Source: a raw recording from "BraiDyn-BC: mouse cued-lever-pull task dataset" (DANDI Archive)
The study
A shared database of wide-field calcium imaging in 25 mice over 15 sessions of learning to pull a lever with the right forelimb within 1 s of a tone, and hold it, for water; rest and sensory-stimulation sessions are also included.

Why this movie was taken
One of many routine recordings, not chosen for its content. Awake, head-fixed, female VGluT1-Cre::Ai162 mouse (VG1-GC#66, 150 days old), training day 13. GCaMP6s in excitatory neurons reports population calcium, not single cells, through intact skull. Olfactory bulbs at top, visual cortex at bottom, left hemisphere on the left. Left panel: blue-excited fluorescence, fixed contrast. Right panel: blue minus violet dF/F (brighter = more active; some blood-flow signal may remain on vessels), relative to each pixel's 25th percentile in the clip, -5.5% (black) to +27.2% (white). Clip 0 to 59.4 s, 199 frames, 0.3 s each (9 raw frames averaged, so faster events blur). No spatial scale. Tones (0.2 s): 3.9, 22.5, 35.2 s (missed); 8.7, 27.2 s (pull too short); 39.2 s (successful, water at 39.6 s). Longer lever pulls: 39.4-41.3, 44.6-46.5, 50.5-51.5 s; brief pulls and licks occur at other times too.

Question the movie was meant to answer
How, if at all, does activity across dorsal cortex relate to tones, lever pulls, licking, water and body movement?

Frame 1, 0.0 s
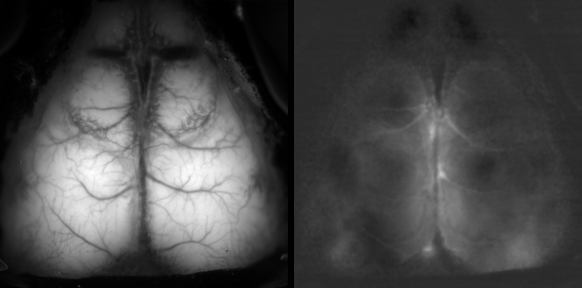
The dorsal cortex of an awake mouse lies under intact skull here, with the olfactory bulbs in front, then frontal and motor cortex, somatosensory cortex, midline retrosplenial cortex and visual cortex at the back. VGluT1-expressing excitatory neurons carry GCaMP6s, whose fluorescence rises when spiking and synaptic input let calcium in. Each pixel pools many cell bodies, dendrites and axons, and the indicator's slow decay stretches brief bursts.

After 12 earlier training days, the task links auditory input to a right-forelimb pull. Because corticospinal output crosses, left forelimb motor cortex should contribute to the pull, but in other mice licking, whisking and posture changes also engage much of dorsal cortex in both hemispheres. The recording tests whether tone, pull, lick and water responses can be separated from that shared activity.

Before the first tone, the cortex is fairly quiet: most motor and somatosensory territory sits near its low reference level, with a dimmer focus in right somatosensory cortex. Retrosplenial cortex and both posterolateral visual regions are modestly higher, probably from ongoing spontaneous activity. The sharpest signals follow the midline sinus and its tributary veins, so they more likely reflect residual blood volume or oxygenation changes than neuronal firing.

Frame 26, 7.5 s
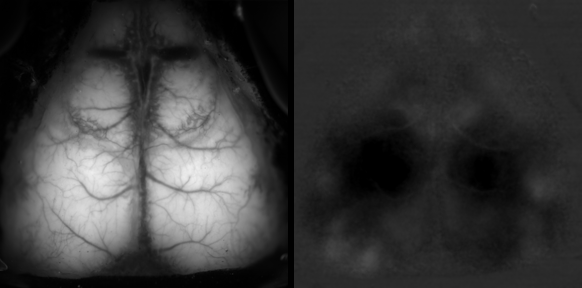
Excitatory activity moves through several widespread, mostly bilateral patterns, then erupts in visual cortex while the animal is still. Before the tone, medial frontal and retrosplenial cortex burst together at 1.8 s. By 2.4 s activity is in medial somatosensory cortex of both hemispheres, in the probable limb areas, and in a stronger left lateral temporal-parietal patch, so none of this is tone-evoked. By 3.6 s limb cortex is suppressed while the midline is slightly raised without the sharp vein pattern, which supports a neuronal part to its earlier signal.

Within about 0.3 s of the missed 3.9 s tone, frontal, limb and visual cortex rise on both sides and stay high to 5.1 s; midline retrosplenial cortex stays low. The mouse licked from 4.0 to 4.9 s without pulling, so sound, licking and arousal overlap here.

All regions then fall below reference by 6.0 s, before visual cortex surges, the right first, to about 20% on both sides at 6.6 s. Raw fluorescence rises too, and neither pull nor lick was recorded, so eye movement, visual input or spontaneous activity are likelier causes than a motor burst. Medial frontal and retrosplenial cortex join at 6.9 s. By 7.5 s only the limb trough remains, deeper on the left; the raw dip is shallower, so blood-flow correction exaggerates its depth.

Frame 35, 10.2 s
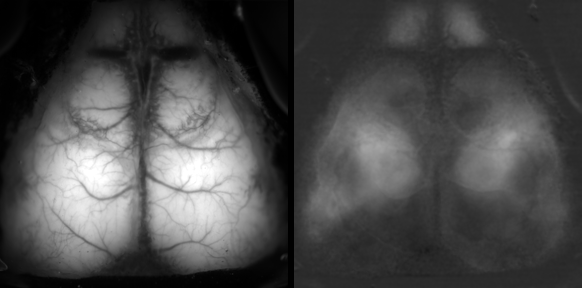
Somatosensory and motor cortex move from a trough into strong bilateral activation just after the second tone, together with licking and ahead of the short pull. At 7.8 s the low state extends into visual cortex. Lateral somatosensory cortex recovers slightly on both sides at 8.1-8.4 s, perhaps spontaneously, but frontal and limb cortex are still below reference at 8.7 s when the tone sounds.

From 9.0 to 9.6 s activity climbs through lateral frontal-motor and limb somatosensory cortex, while medial frontal and visual areas stay low. Licks begin at 8.9 s and the first brief pull comes only at 9.6 s, so most of this rise precedes the pull and fits the sound, the licking or preparation to move. At 10.2 s, with a second brief pull, activity concentrates in limb somatosensory cortex, and the left lateral parietal-temporal region joins. Near symmetry argues against right-forelimb output alone; postural, orofacial and sensory feedback probably contribute.

Both olfactory bulbs, only faint at 8.4 s, are clearly active by 10.2 s, later than limb cortex, plausibly mitral and tufted cells driven by sniffing. The sharp signal along the midline sinus and veins at 9.0-9.3 s, fading afterward, is probably vascular.

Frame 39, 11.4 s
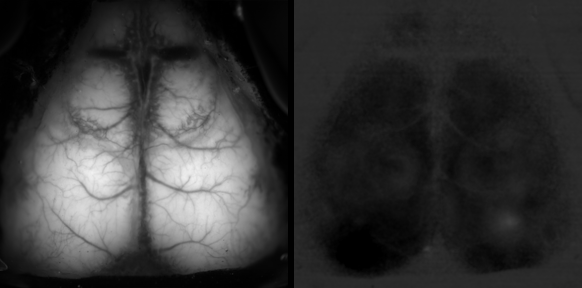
Excitatory drive collapses across dorsal cortex in about a second, ending the burst around the short, unrewarded pull. Limb somatosensory cortex is still strongly active at 10.5 s. By 10.8 s frontal and medial cortex have fallen to or below reference, while the right anterolateral somatosensory focus persists; by 11.1 s only weak lateral patches remain in both hemispheres. With GCaMP6s's slow decay, so fast a fall suggests that much of the firing stopped almost together, perhaps as the licking and pulling that ended by about 10 s gave way to stillness. The violet signal implied by the two panels does not dim as the trough forms, so delayed blood inflow is an unlikely cause of it.

The olfactory bulbs fade slightly later than frontal cortex, the right one last, consistent with sniffing outlasting the frontal activity.

Visual cortex splits between hemispheres: the left drops deepest, while a small right focus emerges from 11.1 s and sharpens by 11.4 s. This is probably local spontaneous activity, resembling the earlier right visual focus. The midline sinus and veins stand out again largely because the surrounding cortex has dimmed.

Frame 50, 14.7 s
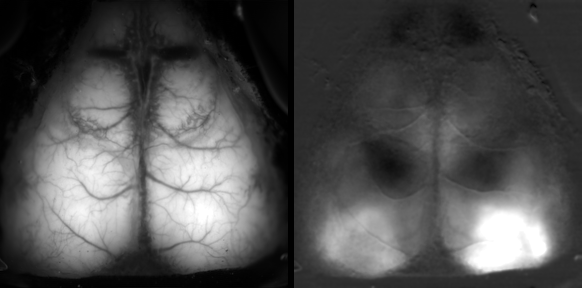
Visual cortex switches from deep suppression to a second abrupt surge, stronger on the right than the one at 6.6 s, with no tone in this interval. At 12.0-12.9 s limb somatosensory cortex is low on both sides, and visual cortex at first, while retrosplenial and medial frontal cortex are raised, a midline pattern resembling the one at 3.6 s. A brief uncued pull at 13.0-13.2 s is accompanied only by a return of limb cortex to about reference, far weaker than the bursts seen so far. A small right visual focus, behind the 11.4 s one, is present from 12.9 s; it persists and spreads across right visual cortex by 14.1 s while the left stays low. Within the next 0.6 s both sides surge, the right beyond the display limit, the left slightly less than at 6.6 s.

Raw fluorescence brightens by over 20% in right visual cortex, supporting a real calcium rise. Relief-like edges at 14.7 s mark a tiny displacement, too small to produce a rise of this size. No pull or lick coincides and body movement was below average, so eye movement, visual input or local activity that was then amplified fit better than a motor burst. Limb somatosensory cortex stays low.

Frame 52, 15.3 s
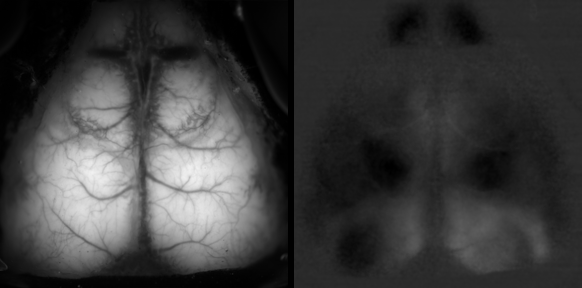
Visual cortex loses its surge within 0.6 s, and the primary and surrounding areas separate as it falls. At 15.0 s the right side is still clearly raised while the left is only modestly active. By 15.3 s a posterolateral focus on the left, probably within primary visual cortex, is below reference, while more medial visual-retrosplenial cortex stays slightly raised. On the right, a lateral strip, perhaps higher visual areas, outlasts the dimmer tissue beside it.

This drop is steep for GCaMP6s, yet raw fluorescence falls just as fast, as it did after 6.6 s, so it is not made by the blood-flow correction. Firing probably ended abruptly; on the right a small rise in blood absorption may have steepened the fall, but the left undershoot shows no sign of blood inflow.

Frontal-motor cortex rises weakly on both sides at 15.0 s, then fades, possibly reflecting arousal. Limb somatosensory cortex remains at the bottom of the corrected scale, although its raw dip is only moderate, and the olfactory bulbs fall further, consistent with reduced sniff-linked drive, though breathing is not visible.

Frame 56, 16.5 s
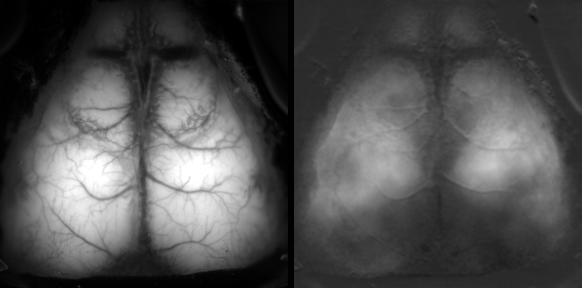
Excitatory activity swings from visual cortex to limb somatosensory and lateral frontal-motor cortex on both sides as the mouse starts moving without a cue: a brief pull (15.5-15.7 s) and licks (15.5-16.0 s) are recorded almost 8 s after the last tone. Weak anterior activity, including left anterior somatosensory cortex, appears at 15.6 s. By 15.9 s both limb areas rise, the left slightly ahead, as expected if the right forelimb adds crossed drive; the right then catches up and is strongest at 16.5 s, after the lever is released. Raw fluorescence brightens there too, supporting a real calcium rise.

Lateral somatosensory cortex, probably including whisker areas, lags: on the left it is still dim at 16.2 s and partly fills in by 16.5 s. Limb and orofacial movement followed by broader sensory feedback would fit, and body movement rises well above average around now. A medial frontal patch on each side stays relatively low, so motor cortex is not recruited uniformly.

Visual and retrosplenial cortex remain low, while the olfactory bulbs recover last, perhaps as sniffing resumes. The brief posterior midline spot at 15.6-15.9 s is probably vascular.

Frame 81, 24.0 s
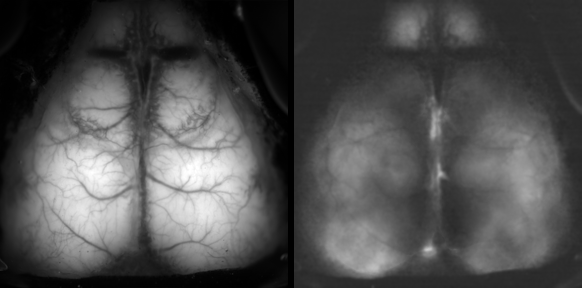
Limb somatosensory cortex sustains the movement-linked burst for more than 2 s, collapses, and gives way to a lateral and posterior pattern that starts before the 22.5 s missed tone. Both limb areas are stronger at 17.7 s, and right lateral somatosensory cortex passes the display limit around 18.0-18.6 s. Licks (17.6-18.2 s), a pull at 18.5 s and high body movement explain this better than one brief twitch, though blood-flow correction adds roughly a third of its size. Limb activity is still high at 18.9 s but falls by about three-quarters by 19.5 s, front and midline lowest. The olfactory bulbs peak at 18.9-19.2 s, slightly after cortex, supporting sniffing as part of a shared aroused state.

By 21.6-21.9 s anterolateral somatosensory and visual cortex are already raised. After the tone, limb foci, especially the right, and left visual cortex rise further, the left reaching the display limit at 23.4 s while right visual cortex falls. No pull or lick was recorded, but body movement was above average, so the tone may only have added to an ongoing rise. By 24.0 s most areas have weakened. Medial frontal and retrosplenial cortex stay low.

The posterior midline spot recurs without displacement edges, favouring a vascular source.

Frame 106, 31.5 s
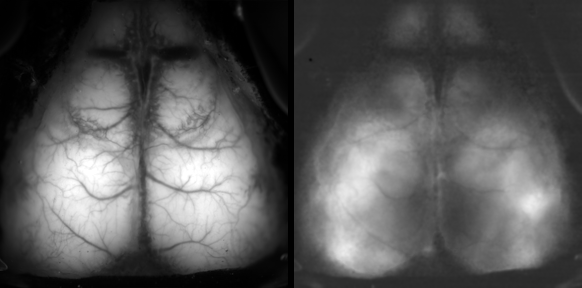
Excitatory activity around the second short pull again begins before its tone, but limb cortex joins only around the tone and pull. After a broad low at 25.2 s, deepest in left limb somatosensory cortex, anterolateral frontal-somatosensory and visual cortex are raised bilaterally by 26.4 s while both limb areas stay low. This may reflect orofacial movement or arousal. Licks start with the tone at 27.2 s and the pull comes at 27.6-27.8 s. At 27.6 s limb somatosensory and more of frontal-motor cortex are active and visual cortex has weakened, resembling the 9.0-10.2 s sequence; limb activity peaks near 28.2 s at over 20%. Near symmetry again argues against right-forelimb output alone.

By 28.8-29.1 s activity has moved from frontal to limb and posterior visual cortex, and the olfactory bulbs, almost silent at 26.4 s, are strong, consistent with renewed sniffing while body movement is high. Most regions fade by 30.3 s. Without another tone, lateral temporal-parietal cortex then activates from 30.9 s, broadly on the left and as a sharp focus on the right by 31.5 s, with weaker medial frontal activity. A brief pull is recorded at 31.3-31.5 s, but the rise begins before it, as if it led into the movement.

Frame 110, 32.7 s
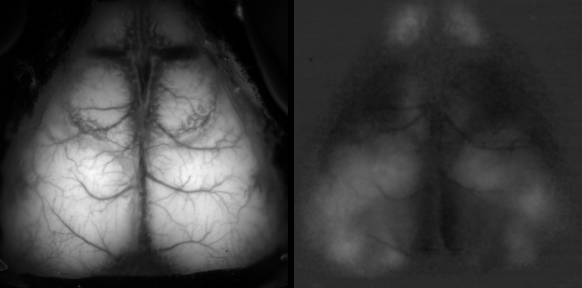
The uncued burst peaks just after a brief pull (31.3-31.5 s) and then collapses within about a second, again with no tone. At 31.8 s the left posterolateral visual cortex reaches the display limit, the lateral bands stay high on both sides and the limb somatosensory areas fill in. Limb areas, left visual cortex and the temporal-parietal foci are the last regions above reference at 32.7 s, while lateral somatosensory cortex has almost emptied. The pull with sensory feedback could explain the limb activity, but the earlier lateral and visual activity needs another source, such as arousal or unrecorded movement.

Excitatory activity shuts down in front first: lateral frontal cortex is below reference by 32.4 s, and anterolateral and retrosplenial cortex by 32.7 s. As at 11 s, reduced firing probably dominates: the frontal undershoot appears in raw fluorescence as well, with little sign of extra blood there, although the veins now stand out dark.

The olfactory bulbs strengthen while cortex begins to fall, peaking around 32.1 s and remaining active, which again suggests that sniffing outlasts the cortical burst.

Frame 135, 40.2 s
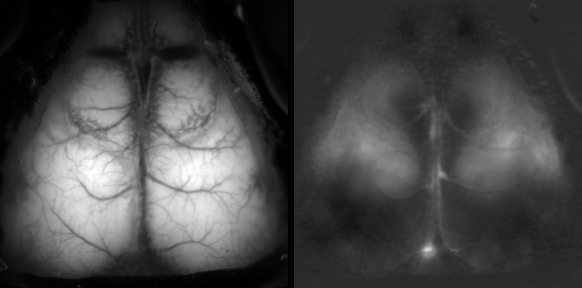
Excitatory cortex enters the first rewarded trial from a quiet state, then activates strongly on both sides. Before that, with no tone, a broad burst at 33.9 s follows a single lick, suggesting brief movement or arousal. By 35.1 s, just before the missed tone, lateral frontal and anterolateral somatosensory cortex are deeply suppressed. Retrosplenial cortex rises at 35.4 s, and as the mouse licks (35.3-36.0 s) without pulling, limb and lateral frontal cortex rise too; by 36.6 s limb cortex is active, more on the left, and the left focus fades last. So even a miss can engage limb areas, probably through orofacial and postural movement.

At 39.0-39.3 s most of cortex is low. Lateral frontal-motor, limb and lateral somatosensory cortex rise by 39.6 s, as the pull (from 39.4 s) and licking (from 39.5 s) begin, and are strongly active by 40.2 s, while medial frontal and visual cortex stay low. The rise is under way when water arrives at 39.6 s, so reward does not start it, but tone, held pull, water and licking then overlap, and near symmetry suggests orofacial and postural contributions.

The olfactory bulbs are still below reference, so sniff-linked drive does not rise together with this burst. The bright sinus and veins are probably vascular.

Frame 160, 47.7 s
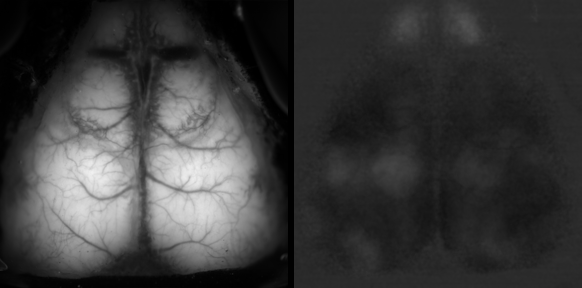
Limb somatosensory and lateral frontal cortex stay active through the rewarded pull, then re-engage on both sides around a later bout of licking and pulling with no tone or water. At 41.4 s, as the first hold ends, both limb areas remain strong and the olfactory bulbs have risen. By 42.6 s frontal activity has weakened and visual cortex is high, especially laterally on the left, with a broad lateral band. At 43.2 s frontal and midline cortex drop below reference and the limb areas barely hold; limb and visual foci and a sharp right anterolateral somatosensory focus return by 43.8 s.

A similar limb-frontal pattern is already building at 44.4 s, with licks from 44.2 s and just before the uncued pull from 44.6 s, and persists at 45.3 s. Neither tone nor water is required, and licking or preparation rather than the pull itself probably starts it. Visual cortex is also active, peaking near 45.0 s, but fades by 46.5 s while the limb areas persist through the hold. At 47.7 s, 1.2 s after release, frontal and lateral cortex are below reference and the left limb area slightly outlasts the right, a weak hint of contralateral bias.

The olfactory bulbs peak near 42.6 s and outlast the frontal collapse, consistent with sniffing.

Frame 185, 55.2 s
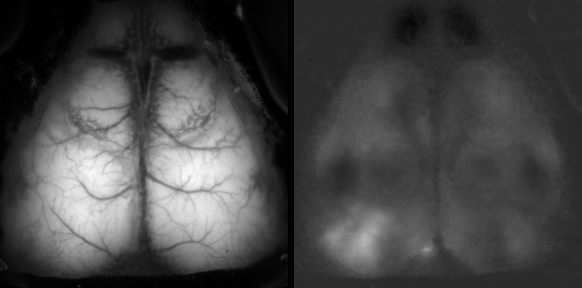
Excitatory activity reorganises around a third long pull, again without tone or water, and again around a shorter pull that follows. At 50.1 s, 0.4 s before the long pull, limb somatosensory and probably primary visual cortex are deeply suppressed on both sides, while retrosplenial and medial frontal cortex are raised. This midline pattern, seen less completely at 3.6 and 12 s, couples regions that belong to a default-mode-like network in awake rats (PMC3220684). No limb build-up precedes the pull here; other mice also show a drop in motor and limb signals before self-initiated pulls (PMC9671502).

Frontal cortex rises first at 50.4-50.7 s, as licking and pulling begin, and limb and anterolateral somatosensory cortex follow by 51.6 s, supporting movement and sensory feedback as drivers.

At 52.8 s most of this has gone, leaving a left visual focus that persists as limb and frontal cortex fall deeply at 54.0 s. The midline pattern then returns at 54.3-54.9 s, with retrosplenial cortex at about 8%, just as a brief uncued pull and licking start (54.7-55.4 s). Frontal and anterolateral cortex rise weakly by 55.2 s while the left visual focus spreads forward, probably local activity or visual input. The olfactory bulbs are well below reference, so sniff-linked drive does not rise with this movement yet.

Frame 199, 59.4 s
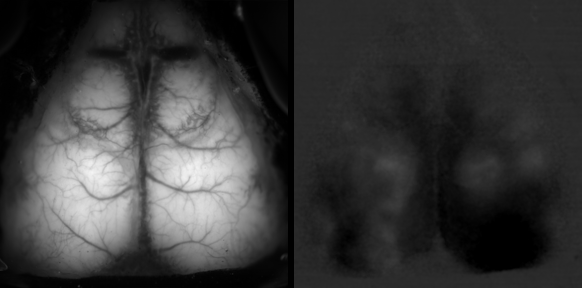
Excitatory activity runs through one more full cycle without a tone or long pull, so bilateral limb activation again does not depend on the trial. At 55.8 s lateral frontal and limb somatosensory cortex are modestly active after the brief pull, while lateral somatosensory patches stay low. By 56.7 s both limb areas and frontal cortex are deeply suppressed, and visual activity has switched from left to right, suggesting the two sides can be driven independently. At 57.0-57.3 s medial frontal and retrosplenial cortex are weakly raised around the still-suppressed limb areas, a fainter version of the 50.1 s midline pattern.

Somatosensory cortex then rises by 57.9 s, stronger on the left, ahead of a brief pull and a lick at 58.3 s, and both limb areas are strong by 58.8 s with the olfactory bulbs modestly raised. The left lead would fit crossed control of the right forelimb, and the early start suggests preparation or a posture change before the lever moved.

By 59.4 s only weak limb foci remain, and right visual cortex falls to the display floor. Raw fluorescence falls there as well, with no sign of extra blood, so reduced firing is the likelier cause.

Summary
Dorsal cortex operates as coupled excitatory networks whose pooled spiking and synaptic calcium GCaMP6s reports. Over this minute, activity alternated between bilateral bursts and troughs that followed the animal's movement closely. Limb somatosensory and lateral frontal-motor cortex activated around short pulls (9-10 and 27.6-28.8 s), brief uncued pulls with licking (15.9-18.9 and 58.8 s), licking after missed tones (5.1 and 36.3 s), the rewarded pull (39.6-41.4 s) and two long uncued pulls (45.3 and 51.6 s). Several bursts collapsed within about a second (11.4, 19.5 and 32.7 s), probably because firing stopped; the raw signal fell too, with little sign of blood inflow. Visual cortex followed its own course, surging on both sides at 6.6 and 14.7 s while body movement was low, and later switching from left to right (55.8-56.7 s). Retrosplenial and medial frontal cortex were raised while limb cortex was suppressed, most clearly at 12.9, 50.1 and 54.6 s. The olfactory bulbs followed limb cortex with a delay of about 0.3-0.6 s.

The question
The movie answers this partly. Movement is the strongest correlate: in 2 s steps, limb activity tracks body movement closely (rank correlation 0.84). Pulls and licks accompany bilateral limb and lateral frontal activity with tone and reward or with neither, so neither is required, and the reward-trial rise began before water could have caused it. Limb cortex also rose by 5-12 percentage points within a second of all six tones, more than chance alignment gives, but licking or pulling followed five of them and body movement was high at the sixth (22.5 s). Another session of this mouse gave the same result, whereas a different mouse that ignored 11 tones without licking showed no limb rise, which suggests that engagement and movement matter more than the sound. After pulls the left limb area exceeded the right by about 2 points (clip average 0.5), a weak contralateral bias that the other session did not reproduce. One reward cannot separate water and licking from the held pull. Aligning many trials with lick, lever and body-video traces is needed.

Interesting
1. Visual cortex surges abruptly in a still animal (6.6 and 14.7 s) and sometimes activates on one side (right at 14.1 s, left at 23.4 and 55.2 s, right at 57.0 s), unlike the limb areas, which rise and fall together. Raw fluorescence rises too, and the displacement at these moments is too small to explain it. The events are clear; their cause is uncertain. Recordings in darkness with both eyes tracked would separate visual input and eye movement from spontaneous activity.

2. Retrosplenial and medial frontal cortex rise as limb cortex falls (12.9, 50.1, 54.6 s, weaker at 57.0 s), and four uncued movements (13.0, 15.5, 50.4 and 54.7 s) began from this state, perhaps a quiet, default-mode-like state. The midline-limb balance before movements was higher than chance here and in another session of this mouse. Confidence is moderate for the pattern and low for its role, because the surge at 6.6 s shows it without any recorded movement following within 2 s. Pupil tracking and a GFP control for blood artefacts would test it.

3. The olfactory bulbs seem to outlast cortical bursts (32.1-32.7 s) or to be silent at their start (40.2 s), but both follow from one consistent lag behind limb cortex (peak correlation 0.80), which two other movies, one from another mouse, also show. Sniffing that builds up with movement-linked arousal could explain it. Confidence is good for the lag and low for sniffing. Nasal airflow recording, then naris occlusion, would test it.

